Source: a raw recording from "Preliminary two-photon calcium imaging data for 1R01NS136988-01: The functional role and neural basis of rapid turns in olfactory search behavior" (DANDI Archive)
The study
The authors image GLNO neurons, which relay self-motion information through the paired noduli of the central complex to the EPG compass neurons that track heading. Tethered flying Drosophila receive mechanical or visual stimulation simulating rotation at different speeds, to ask how mechanosensation helps estimate self-rotation during rapid flight turns (saccades).

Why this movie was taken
It is one of many sessions, here with visual yaw motion, in a 3-day-old female (sub-29; UAS-GCaMP7f;UAS-tdTomato x Gal4-R76E11). The two noduli lie one above the other; which is the fly's left is not stated. Left panel: GCaMP7f, brighter with calcium. Right panel: tdTomato, an activity-independent reference, same field. Channels were assigned from their dynamics, as the file's labels appear swapped. The clip is a 59.69 s excerpt (raw frames 461-1402 of 3104), 157 frames about 0.38 s apart, each averaging 6 raw frames, so faster changes are blurred. Background was subtracted, the image smoothed and enlarged 4x, and contrast fixed separately per panel. Motion and bleaching are uncorrected. Stimulus times, wing movements and scale are not given; the view may be rotated or mirrored. Nobody chose it for what it shows, so it may be uneventful.

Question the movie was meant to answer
Does GLNO calcium in each nodulus change over time during a session with visual yaw motion, and how do the two sides compare?

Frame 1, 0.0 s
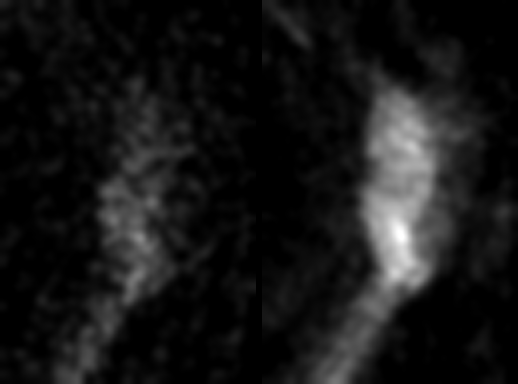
GLNO neurons carry self-motion signals from the lateral accessory lobe and gall to their terminals in the paired noduli, each cell supplying only the nodulus of its own side (PMC6283239). Connectome work places these terminals upstream of PEN neurons (PMC9477501), which push the EPG heading bump around the compass when the fly turns (PMC5440168). Turning in opposite directions should therefore drive the left and right noduli differently, and visual yaw motion tests whether GLNO calcium carries such a signed rotation signal.

The tdTomato reference shows the GLNO arbors as two abutting noduli, one above the other, with a slight narrowing probably marking the midline between them. A labelled neurite bundle runs away from the lower nodulus.

Both noduli start with low calcium: GCaMP7f is faint and grainy, though averaged over each nodulus it is well above the tissue-free background, so resting activity can be followed. The lower nodulus is nearly twice as bright as the upper one. tdTomato is only about a sixth brighter there, so extra labelled membrane explains little of this, and a real side-to-side difference in activity is more likely. A single frame cannot tell whether the fly is seeing motion, and only a GCaMP7f change without a comparable tdTomato change will count as a response.

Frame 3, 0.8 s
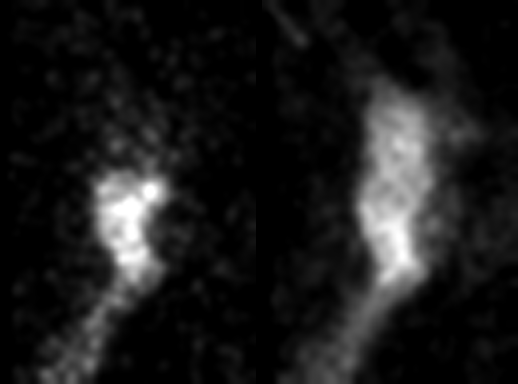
The GLNO terminals of the lower nodulus are strongly activated while those of the upper nodulus stay quiet. GCaMP7f nearly doubles across the lower nodulus by 0.4 s and climbs to about 2.5 times its starting level by 0.8 s, stopping sharply at the presumed midline. The tdTomato reference rises there by only about a tenth, so calcium has risen in these terminals; motion or extra membrane in focus cannot account for it. This also means the two sides now differ in activity, beyond any difference in labelling.

GCaMP7f can rise within about 0.1 s, so the continued climb suggests spiking, and calcium entry through voltage-gated channels, is being sustained. The bundle brightens only modestly, as expected if calcium enters mainly at terminals.

One-sided drive is what a signed rotation signal would look like, and could push PEN neurons to shift the heading bump. Visual yaw or the fly's own attempted turn could be the source; without stimulus or wing records, they cannot be separated. In other work, fly GLNO neurons are reported to rely mainly on motor signals, with visual input as an alternative (PMC11703117). The upper nodulus stays at about its dim starting level, so no clear inhibition shows there.

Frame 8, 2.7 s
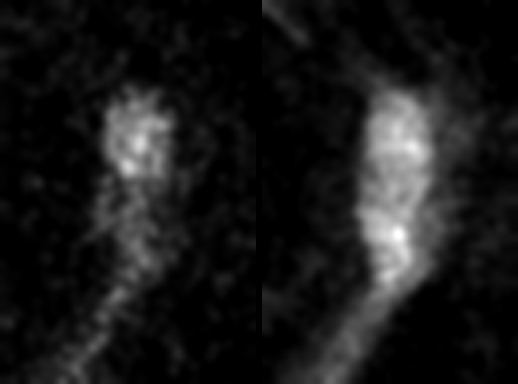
GLNO activity switches sides. Calcium in the lower nodulus stays high through about 1.5 s, begins to ease by 1.9 s, is past the halfway point of its fall by 2.3 s and has mostly collapsed by 2.7 s. The upper nodulus is barely raised at 2.3 s but is clearly the more active side at 2.7 s, again with a sharp edge at the presumed midline. tdTomato is about a tenth brighter on whichever side is active, probably sensor light leaking into the reference channel; this is far too little to explain the exchange, so the terminals themselves have changed activity. The upper terminals' earlier silence therefore reflected weak drive, not missing sensor or poor focus.

Opposite responses in sequence are what a signed rotation signal predicts. Probably the visual motion, or the fly's attempted turn, stopped or reversed near 2 s. The lower side's fall also includes slow calcium clearance and unbinding from GCaMP7f, so its drive may have ended earlier. Opposite tuning of the inputs or inhibition between sides could produce the exchange. The neurite bundle dims more slowly than the lower terminals, as expected if its fibres supply that side but clear calcium less quickly.

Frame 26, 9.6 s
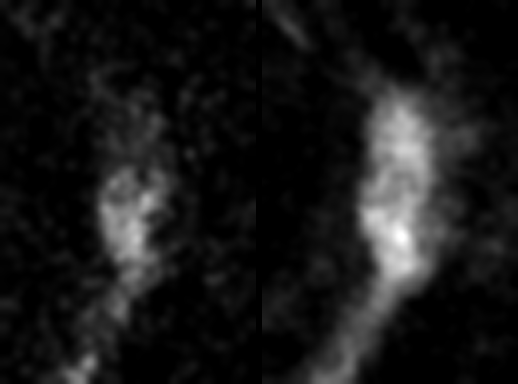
GLNO drive keeps alternating between the noduli. The upper terminals stay active through 4.2 s, fall by 5.0 s to a weak level only a little above the lower side, recover by 5.4-5.7 s and reach their strongest calcium at 7.3 s. They fade by 8.4 s, and from 9.2 s the lower terminals are the active side again. The tdTomato outline shows no such exchange, so the alternation is neural.

The same side firing in two separate bouts suggests repeated rotation in one direction, with a pause or weaker drive between, then a reversal; successive visual yaw pulses or the fly's own turns could produce this. The lower nodulus drifts down through the upper bouts; continued calcium clearance explains this as well as push-pull suppression would.

The neurite bundle goes quiet during the upper peak and brightens with the lower nodulus, strengthening the idea that it mainly supplies that side. A second, thin neurite approaching the upper nodulus from its far side does the opposite: it brightens with the upper terminals and fades as the lower ones take over. It is probably part of the opposite hemisphere's GLNO input, mostly outside the focal plane.

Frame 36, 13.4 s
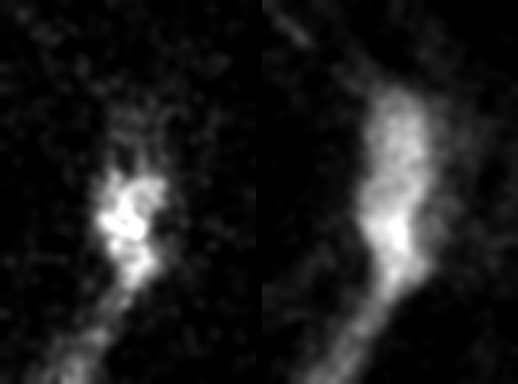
The lower GLNO terminals fire in two bouts without handing over to the other side. Their calcium climbs to a peak around 10.3-11.1 s, eases by 11.5 s and sinks almost to the upper nodulus's level by 12.6 s. By 13.4 s it has surged back, to at least the earlier peak. tdTomato in the lower nodulus brightens only slightly, far too little to explain this rebound.

This mirrors the upper side's earlier double bout, so the noduli do not simply take turns. A pause in drive can bring both sides to a similar low state, and the same side can then be driven again. Repeated yaw in one direction, or repeated turn attempts, would produce this. The decline of about 1.5 s probably combines waning drive with calcium clearance, whereas the renewed rise takes under 1 s.

The upper nodulus stays weak but rises by about half for one frame at 12.6 s, exactly when the lower side is lowest, well outside its frame-to-frame scatter. It could be brief opposite drive or release from suppression. The neurite bundle again dims and recovers with the lower terminals.

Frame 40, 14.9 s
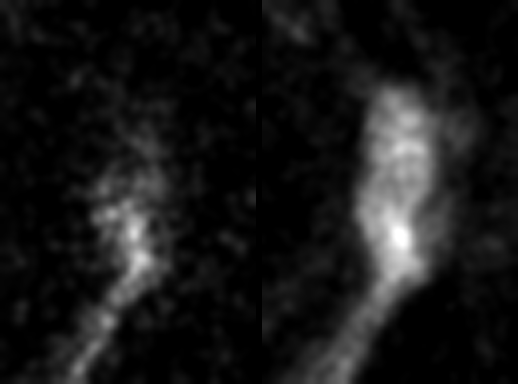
The second bout of drive to the lower GLNO terminals ends. Their calcium holds near peak through 13.8 s, eases over 14.2-14.5 s and has lost more than half of its rise by 14.9 s, while tdTomato keeps its shape and dims by only about a tenth, so this is a loss of activity. The upper nodulus stays weak. As at 12.6 s, the lower side quiets without an immediate handover, consistent with rotation drive stopping rather than reversing, though a reversal could still follow.

A fall spread over about a second probably mixes waning spiking with calcium extrusion and GCaMP7f unbinding, so the drive may have weakened soon after 13.8 s.

The remaining signal lies mainly near the entry of the neurite bundle, while the part of the nodulus nearest the midline is dimmest. Dense labelling does not explain this, because both parts were similarly bright at full activity; the entry end keeps about three-quarters of its active level while the midline end keeps under half. Calcium therefore seems to clear more slowly where the neurites enter. The bundle also dims much less than the terminals, which fits the same slower clearance.

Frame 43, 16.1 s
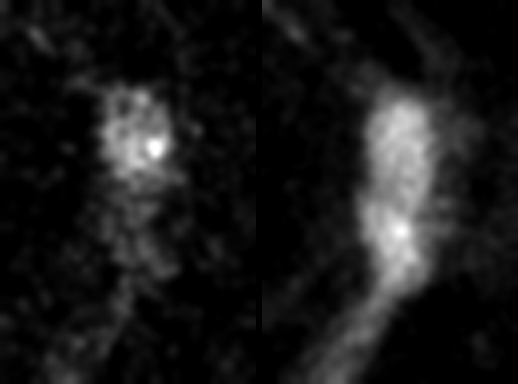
The GLNO system completes the handover left open at 14.9 s: after a brief low state, drive passes to the upper nodulus. Calcium in the lower terminals sinks by 15.3 s to nearly the upper side's faint level. The upper terminals are modestly raised at 15.7 s and clearly dominant by 16.1 s, while the lower ones stay weak. tdTomato shows only small shifts in shape and brightness, so this is a change in neural activity.

The lower side quieted before the upper side rose, so drive probably stopped briefly and then reversed, although lingering calcium blurs the timing. Two lower bouts followed by an upper one mirror the earlier order, which hints at a structured visual yaw sequence, but self-generated turns remain possible.

The upper nodulus's brightest point, near the midline, has no tdTomato counterpart. It may be a few strongly driven terminals, but one frame cannot exclude noise. The neurite bundle also dims by 16.1 s, later than the lower terminals, in keeping with slower calcium clearance in its fibres.

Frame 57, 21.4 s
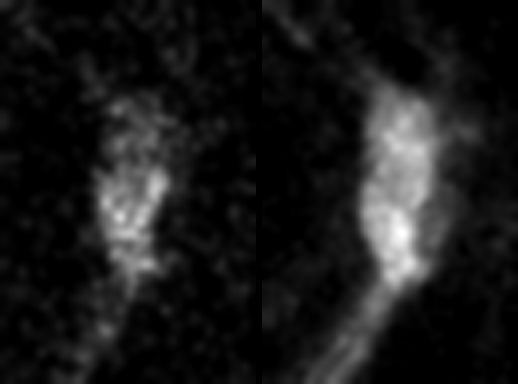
The upper GLNO terminals go through a second bout of drive, then the system flips to the lower nodulus. Upper calcium stays raised through 18.0 s, drops by 18.7 s to a weak level not far above the lower side, rebounds by 19.5 s and is strongest around 20.7 s. By 21.4 s the lower terminals dominate and the upper ones are weak. tdTomato brightens slightly in the lower nodulus at the end, but shows no collapse in the upper one, so the exchange is neural.

This repeats the sequence of two bouts on one side, then the other, strengthening the case for a structured yaw stimulus, although self-generated turns are not excluded. The final switch takes at most 0.7 s, faster than the handover near 15 s. Drive probably reversed with little pause; active suppression of the upper side could also speed its fall.

The bright spot at 16.1 s does not persist in place, making noise more likely than a fixed set of terminals. The neurite bundle brightens modestly again with the lower nodulus.

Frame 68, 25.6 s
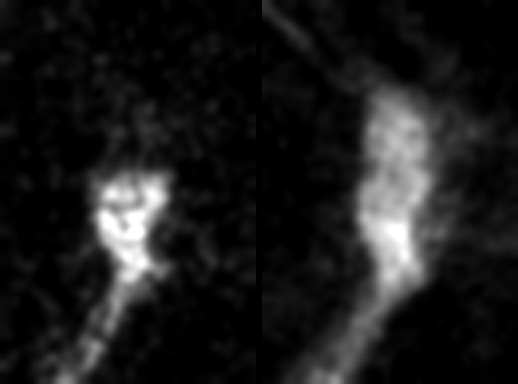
The lower GLNO terminals receive two more bouts of drive, the second at least as strong as any so far. Their calcium is moderate at 21.8-22.2 s and climbs through 22.6-23.7 s. It drops by 24.1 s, reaches a low at 24.5 s, recovers by 24.9 s and peaks at 25.6 s. The upper side stays weak throughout, so this is one continuous turn of the lower side with a stepped build-up.

tdTomato stays bright through the dip and shows no matching surge at 25.6 s, so these are changes in activity. Another double bout on one side fits repeated yaw pulses, though repeated turn attempts remain possible. Calcium halves in about 0.6 s at the dip, so a simple stop in drive followed by clearance could account for it without inhibition.

The upper nodulus is faintest while the lower one peaks, but its single-frame values scatter too much for this to show push-pull suppression. The bundle also stays bright and rises a little at 25.6 s without a tdTomato increase, so calcium probably rises in the neurites as well as the terminals.

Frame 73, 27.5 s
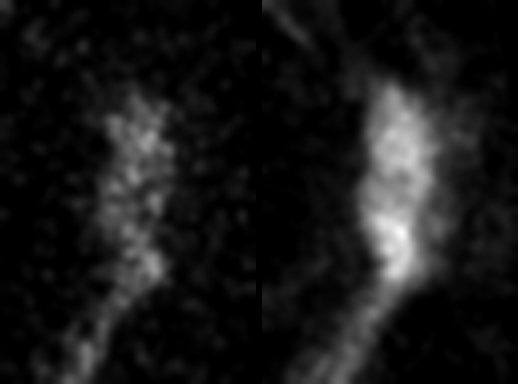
The lower GLNO terminals' strong bout ends, and the upper terminals begin to activate. Lower calcium is still near its peak at 26.0-26.4 s. It eases clearly by 26.8 s, more by 27.2 s, and falls to roughly the upper side's level at 27.5 s. tdTomato there falls only by about a tenth, so activity is being lost.

Once it begins, the fall takes about 0.65 s to halve, much like the fall into the dip at 24.5 s. A stop in rotation drive near 26.4 s followed by calcium clearance would therefore be enough, although a gradual tapering of drive cannot be excluded. The part of the nodulus near the bundle entry again loses its calcium last.

The upper nodulus is only faintly visible until 27.2 s, then rises across its whole extent within one frame. tdTomato brightens slightly there too, but too little to account for it. The near balance may be a handover caught midway, with new upper drive overlapping residual lower calcium, or weak activity on both sides. Only a further upper rise would confirm a reversal.

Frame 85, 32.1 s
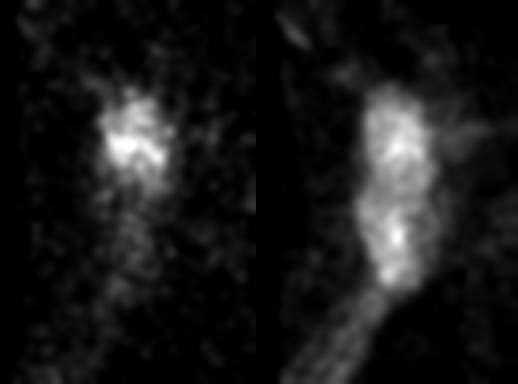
The reversal suspected at 27.5 s is confirmed: drive passes to the upper GLNO terminals, whose calcium surges by 27.9-28.3 s while the lower ones weaken. The upper response then decays through 29.1 and 29.8 s, and by 30.6 s both noduli are at a similar resting level. tdTomato keeps its outline, so the system is truly quiet for almost a second, as if rotation drive had stopped without reversing. A dim GCaMP7f signal remains above background in both, and the upper side is no dimmer now than during the lower bouts, so this is probably its resting level.

The upper terminals stir slightly at 31.4 s and are strongly active from 31.8 s. tdTomato brightens modestly there, too little to explain the surge, and in the same place as the calcium, as leaked sensor light would.

The two-bouts-per-side pattern thus recurs, with about 3.9 s between bout onsets, somewhat longer than the roughly 3 s of the last lower pair. Variable stimulus timing or self-generated turns could explain this. The neurite bundle stays dim during the second upper bout, again fitting supply mainly to the lower side.

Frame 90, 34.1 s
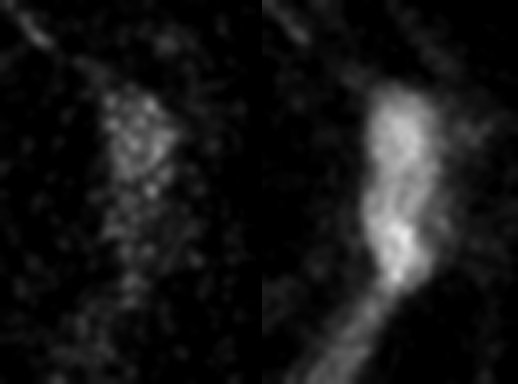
The second bout of drive to the upper GLNO terminals peaks and ends without a handover yet. Their calcium stays high through 32.9 s, eases at 33.3 and 33.7 s, and by 34.1 s is only modestly above the lower nodulus, which stays weak throughout. tdTomato dims by about a tenth in the upper nodulus and keeps its outline; that small change keeps step with the calcium, as leaked sensor light would, so the fall is lost activity rather than a focus change.

The decline takes just over a second, probably mixing waning drive with calcium clearance. With no lower-side rise, the rotation drive has more likely stopped than reversed. If the two-bouts-per-side sequence holds, the lower terminals should be driven next.

The brightest terminals differ from frame to frame, so shot noise and small tissue movements, not a fixed patch of strongly driven terminals, probably produce these bright points. The thin neurite on the far side of the upper nodulus is bright during this bout, while the lower bundle stays dim, as in earlier upper bouts.

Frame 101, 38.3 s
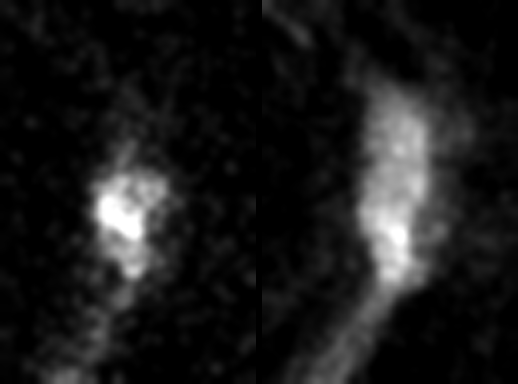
Drive passes to the lower GLNO terminals in two unequal steps, as the two-bouts-per-side sequence predicted. Their calcium rises modestly by 34.8 s, when the upper side is about equally active, and peaks weakly at 35.2 s, clearly leading. It then eases through 36.0 s and sinks to a low by 37.5 s, when the upper side is also quiet. By 38.3 s the lower terminals have surged far above the first step while the upper ones stay faint.

tdTomato does not move measurably and brightens only slightly, so the surge is neural. Such unequal bouts suggest that drive varies in strength: yaw speed may differ, or the fly's own turning may add to a visual input.

The strongest calcium lies toward the midline from the densest tdTomato, so labelling alone does not explain it. The midline end also led the bundle end as calcium rose at 0.4 and 9.9 s. Terminals probably fill with calcium faster than the neurite-rich entry. The neurite bundle also brightens, without a tdTomato increase.

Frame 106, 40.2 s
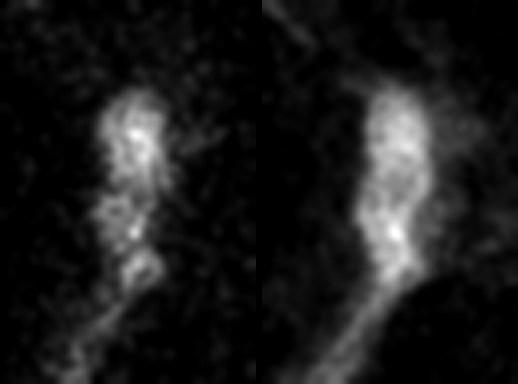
The rotation drive flips from the lower to the upper GLNO terminals with no visible pause. Lower calcium stays high through 39.4 s and is only modestly lower at 39.8 s, while the upper nodulus remains faint. By 40.2 s the upper terminals have activated across their whole extent and the lower ones have dropped to a moderate level. tdTomato brightens slightly in the upper nodulus, far too little to explain this, and stays bright in the lower one, so the exchange is neural.

Unlike the handover near 15 s, no shared low state intervenes, so drive probably reversed directly. The remaining lower signal is more likely calcium still being cleared, or the two states blurred by frame averaging, than co-activation. The reversal follows two lower bouts, again fitting the two-per-side sequence, although a self-generated turn remains possible.

The remaining lower calcium is strongest near the bundle entry, as at 14.9 s, and the bundle itself stays visible at the switch, again clearing more slowly than the terminals.

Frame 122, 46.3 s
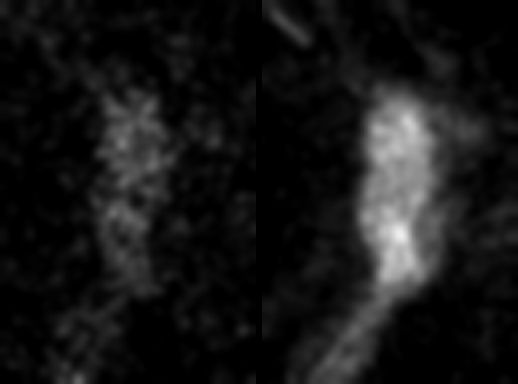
The upper GLNO terminals hold the rotation drive for about 6 s, their longest unbroken active period so far, before falling quiet. Their calcium eases modestly at 41.3 s, recovers by 42.1 s, dips again at 44.0 s, recovers at once and stays raised through 45.9 s, ending sharply at the presumed midline. By 46.3 s it has dropped to only slightly above the lower side's level. tdTomato keeps its shape and changes little, so both the persistence and the loss reflect activity.

The lower terminals lose their leftover signal by 41.3 s and stay weak, supporting clearing calcium rather than co-activation at the 40.2 s switch. The neurite bundle dims after them.

Sustained calcium implies continued or closely repeated drive, since GCaMP7f decay alone could not hold it up this long. About 6 s is also how long each earlier upper pair of bouts lasted from first rise to last fall, so the shallow dips may be where merged bouts meet. The side-to-side timing therefore holds here even though the pause is filled in, either by longer yaw motion or by the fly's own turning. The final near balance could mean stopped drive or an early handover.

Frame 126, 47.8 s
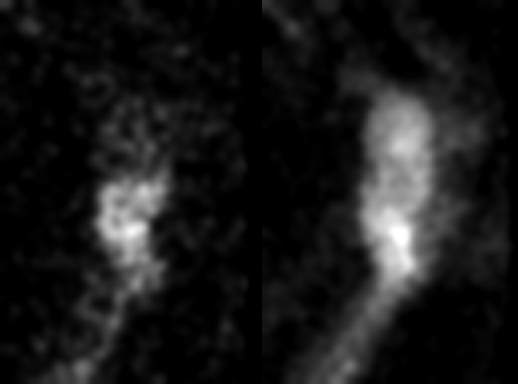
The rotation drive stops briefly, then returns on the opposite side, activating the lower GLNO terminals. Both noduli sit near their resting level at 46.7-47.1 s, so the near balance at 46.3 s was the upper side falling quiet rather than a handover already well under way. Lower calcium then rises moderately by 47.4 s and surges by 47.8 s, ending sharply at the presumed midline, while the upper terminals stay weak. tdTomato brightens slightly in the lower nodulus, too little to explain the surge.

This handover passes through a shared low state, like the one near 15 s and unlike the direct flip at 40.2 s. The system can therefore reverse with or without a pause, probably depending on the timing of yaw motion or the fly's own turns.

The neurite bundle also brightens at 47.8 s, partly as a narrow strand reaching the lower nodulus. A few active fibres may carry calcium there, but noise could shape such a fine line in one frame.

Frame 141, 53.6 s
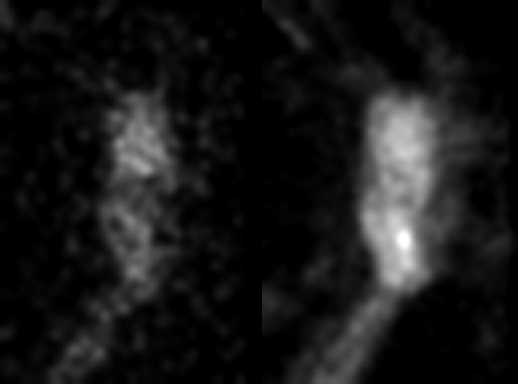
The lower GLNO terminals complete a double bout of drive, then activity begins to pass to the upper nodulus. Lower calcium grows beyond its 47.8 s level to a peak at 49.0-49.4 s, eases from 49.7 s to a weak but still dominant level at 50.1-50.5 s, and surges again by 50.9 s, staying high through 52.0 s. By 52.8 s it has fallen by about half and by 53.2 s both sides are low; at 53.6 s the upper terminals lead modestly. tdTomato changes little through these swings, so they are neural.

The two-per-side pattern reappears clearly after the merged upper period around 40-46 s, favouring structured yaw motion, though repeated turn attempts remain possible. The incomplete fall at 50.5 s suggests that drive resumed before calcium had cleared. The upper lead could be an early reversal, with lower calcium still clearing, but it is still weak.

The neurite bundle carries a broader signal at 49.0-51.7 s, so the single narrow strand at 47.8 s was probably noise rather than a few active fibres.

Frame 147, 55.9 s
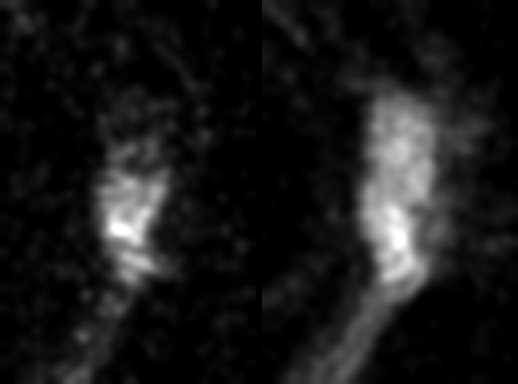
The upper GLNO terminals complete a modest bout, then drive passes abruptly to the lower nodulus. The lead at 53.6 s was an early reversal: upper calcium grows to about two-thirds of its strongest level through 54.0-54.3 s while the lower side fades, eases over 54.7-55.1 s, and by 55.5 s both noduli are near their resting level. By 55.9 s the lower terminals have surged and the upper ones are faint. tdTomato changes by only about a seventh, so the bout and the surge are neural.

The lower side goes from quiet to about three-quarters of its strongest response within one frame, much as fast as its other onsets, so the drive is brisk but not unusual in strength. Its timing is unusual. It comes about 2 s after the upper onset, when earlier upper pairs were pausing, and in those pauses the lower side stayed quiet. A self-generated turn could have intruded into a visual sequence, or the sequence may not be fixed.

The lower nodulus looks streaked and its tdTomato edge rippled, probably from movement, so its brightest spot need not mark a distinct terminal subset.

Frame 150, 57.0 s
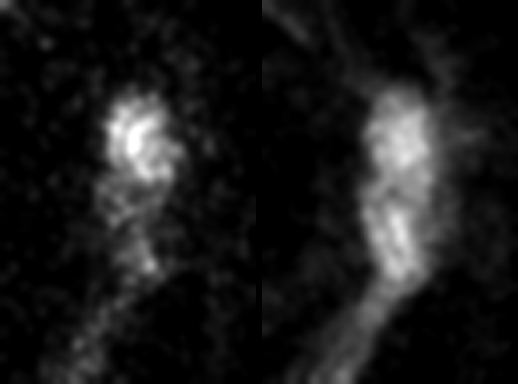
The rotation drive reverses again after a single brief lower bout, passing straight to the upper GLNO terminals. Lower calcium holds through 56.2 s and has eased to a moderate level by 56.6 s, while the upper side is still weak. By 57.0 s the upper terminals have surged, clearly more strongly than in their modest bout at 54.0 s. tdTomato brightens slightly in the upper nodulus and dims slightly in the lower, far too little to explain the exchange.

The lower side weakened before the upper one rose, but no shared low state intervened, much as at 40.2 s. Its drive probably ended shortly before the opposite input arrived, with calcium still clearing.

The new upper bout begins about 3.2 s after the modest one at 53.6 s, the spacing of earlier upper pairs. It is therefore probably the second half of the expected pair, with the lower burst of about 1 s inserted in the pause. That would fit a continuing yaw sequence with one extra turn by the fly, though neither can be seen directly.

The residual lower calcium is clearest near the bundle entry, as at 14.9 s, and the bundle itself stays visible, again outlasting the terminal response.

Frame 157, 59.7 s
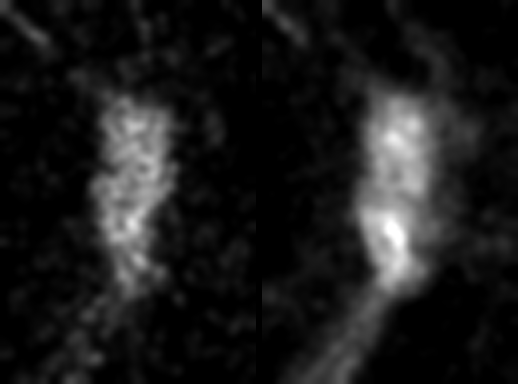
Both noduli end the excerpt moderately active together, the longest overlap so far at this level. The upper GLNO terminals hold their strong bout through 58.9 s, while the lower side first loses its residual calcium. By 58.9 s the lower terminals are rising before the upper ones have quieted, and at 59.3-59.7 s the two sides are about equally bright, well above the shared lows. tdTomato rises slightly in the lower nodulus and falls slightly in the upper one, in step with the calcium and too little to explain it.

A reversal caught midway is the likeliest reading. The lower rise begins about 12 s after the previous lower period began, close to the spacing seen throughout, and comes after a second upper bout. Brief overlaps also occurred at the 27.5 and 40.2 s handovers, with new calcium on one side and clearing calcium on the other. The upper signal falls little between 59.3 and 59.7 s, however, and the lower one does not surge, so weak drive to both sides, perhaps from a non-directional flight-related input, is still possible. The clip ends before this can be settled.

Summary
GLNO neurons carry self-motion signals into the paired noduli, each cell to its own side (PMC6283239). Other work places their terminals upstream of PEN neurons, which move the EPG heading estimate (PMC9477501, PMC5440168). A turn signal should therefore appear as unequal drive to the two sides.

Here the active side alternates. The lower terminals fire from about 0.4 to 2 s, then the upper ones in two bouts (2.7-8.5 s). Further double bouts follow in the lower (9.2-15 s), upper (15.7-21 s), lower (21.4-27 s), upper (27.9-34 s) and lower (34.8-40 s) noduli. The upper side then stays active for about 6 s from 40.2 s, with only shallow dips, and the lower fires twice more (47.4-52.5 s). The last upper pair starts at 53.6 and 57.0 s, with a lower burst of about 1 s in its pause (55.9 s). The clip ends with the lower side rising while the upper is still raised.

Some handovers pass through a shared low state (near 15 and 47 s); others are direct (40.2 and 57.0 s). tdTomato rises by only 10-20% on the active side, in a fixed ratio to GCaMP7f, probably leaked sensor light; the exchanges are calcium changes.

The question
The movie partly answers it. GLNO calcium clearly changes in each nodulus, and the sides usually respond at different times (correlation about -0.7). The lower side alone is raised at 0.8, 13.4, 38.3, 47.8 and 55.9 s, and the upper side leads at 7.3, 20.7, 32.1, 40.2 and 57.0 s, without comparable tdTomato changes. The sides are not strictly exclusive: both rest at 30.6 and 46.7-47.1 s, and both are moderately active at 59.3-59.7 s, most likely a handover.

This fits a signed rotation signal. Its regular timing points to an external yaw programme, but without stimulus times, wing records or the noduli's identities the movie cannot separate vision from the fly's own turning, assign turn directions, or compare true response sizes. Fly GLNO neurons are reported to rely mainly on motor signals, with vision as an alternative (PMC11703117), so turns the fly makes in response to the stimulus could carry the same rhythm.

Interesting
1. The side-to-side difference repeats every 12.6 s, usually with paired bouts about 3 s apart. A clip from this fly's other yaw session and one from another fly show a similar period and, counted from the start of each recording, nearly the same phase. Clips from two other yaw flies and a mechanosensory session do not show it clearly. I am fairly confident an external sequence sets the rhythm, unsure whether GLNO cells follow vision or the fly's response. Aligning calcium to stimulus and wing records, then repeating in darkness, would test it.

2. The lower burst at 55.9 s falls in the pause of an upper pair, where the lower side was otherwise quiet, and the second upper bout still starts on time. A self-generated turn superimposed on the sequence could produce this. Confidence is low to moderate, since it happens once. Wing-beat records would show whether a saccade occurred then.

3. Each nodulus seems to have its own input neurites. The bundle beside the lower nodulus follows it closely (correlation 0.90) but takes roughly 0.7-1.5 s to lose half its calcium, against 0.4-0.65 s in the terminals. A thin neurite on the far side brightens about twofold with the upper nodulus. Confidence is moderate for the pairing, lower for slower clearance in neurites. Single-cell labelling and decay times measured at a faster frame rate would test this.

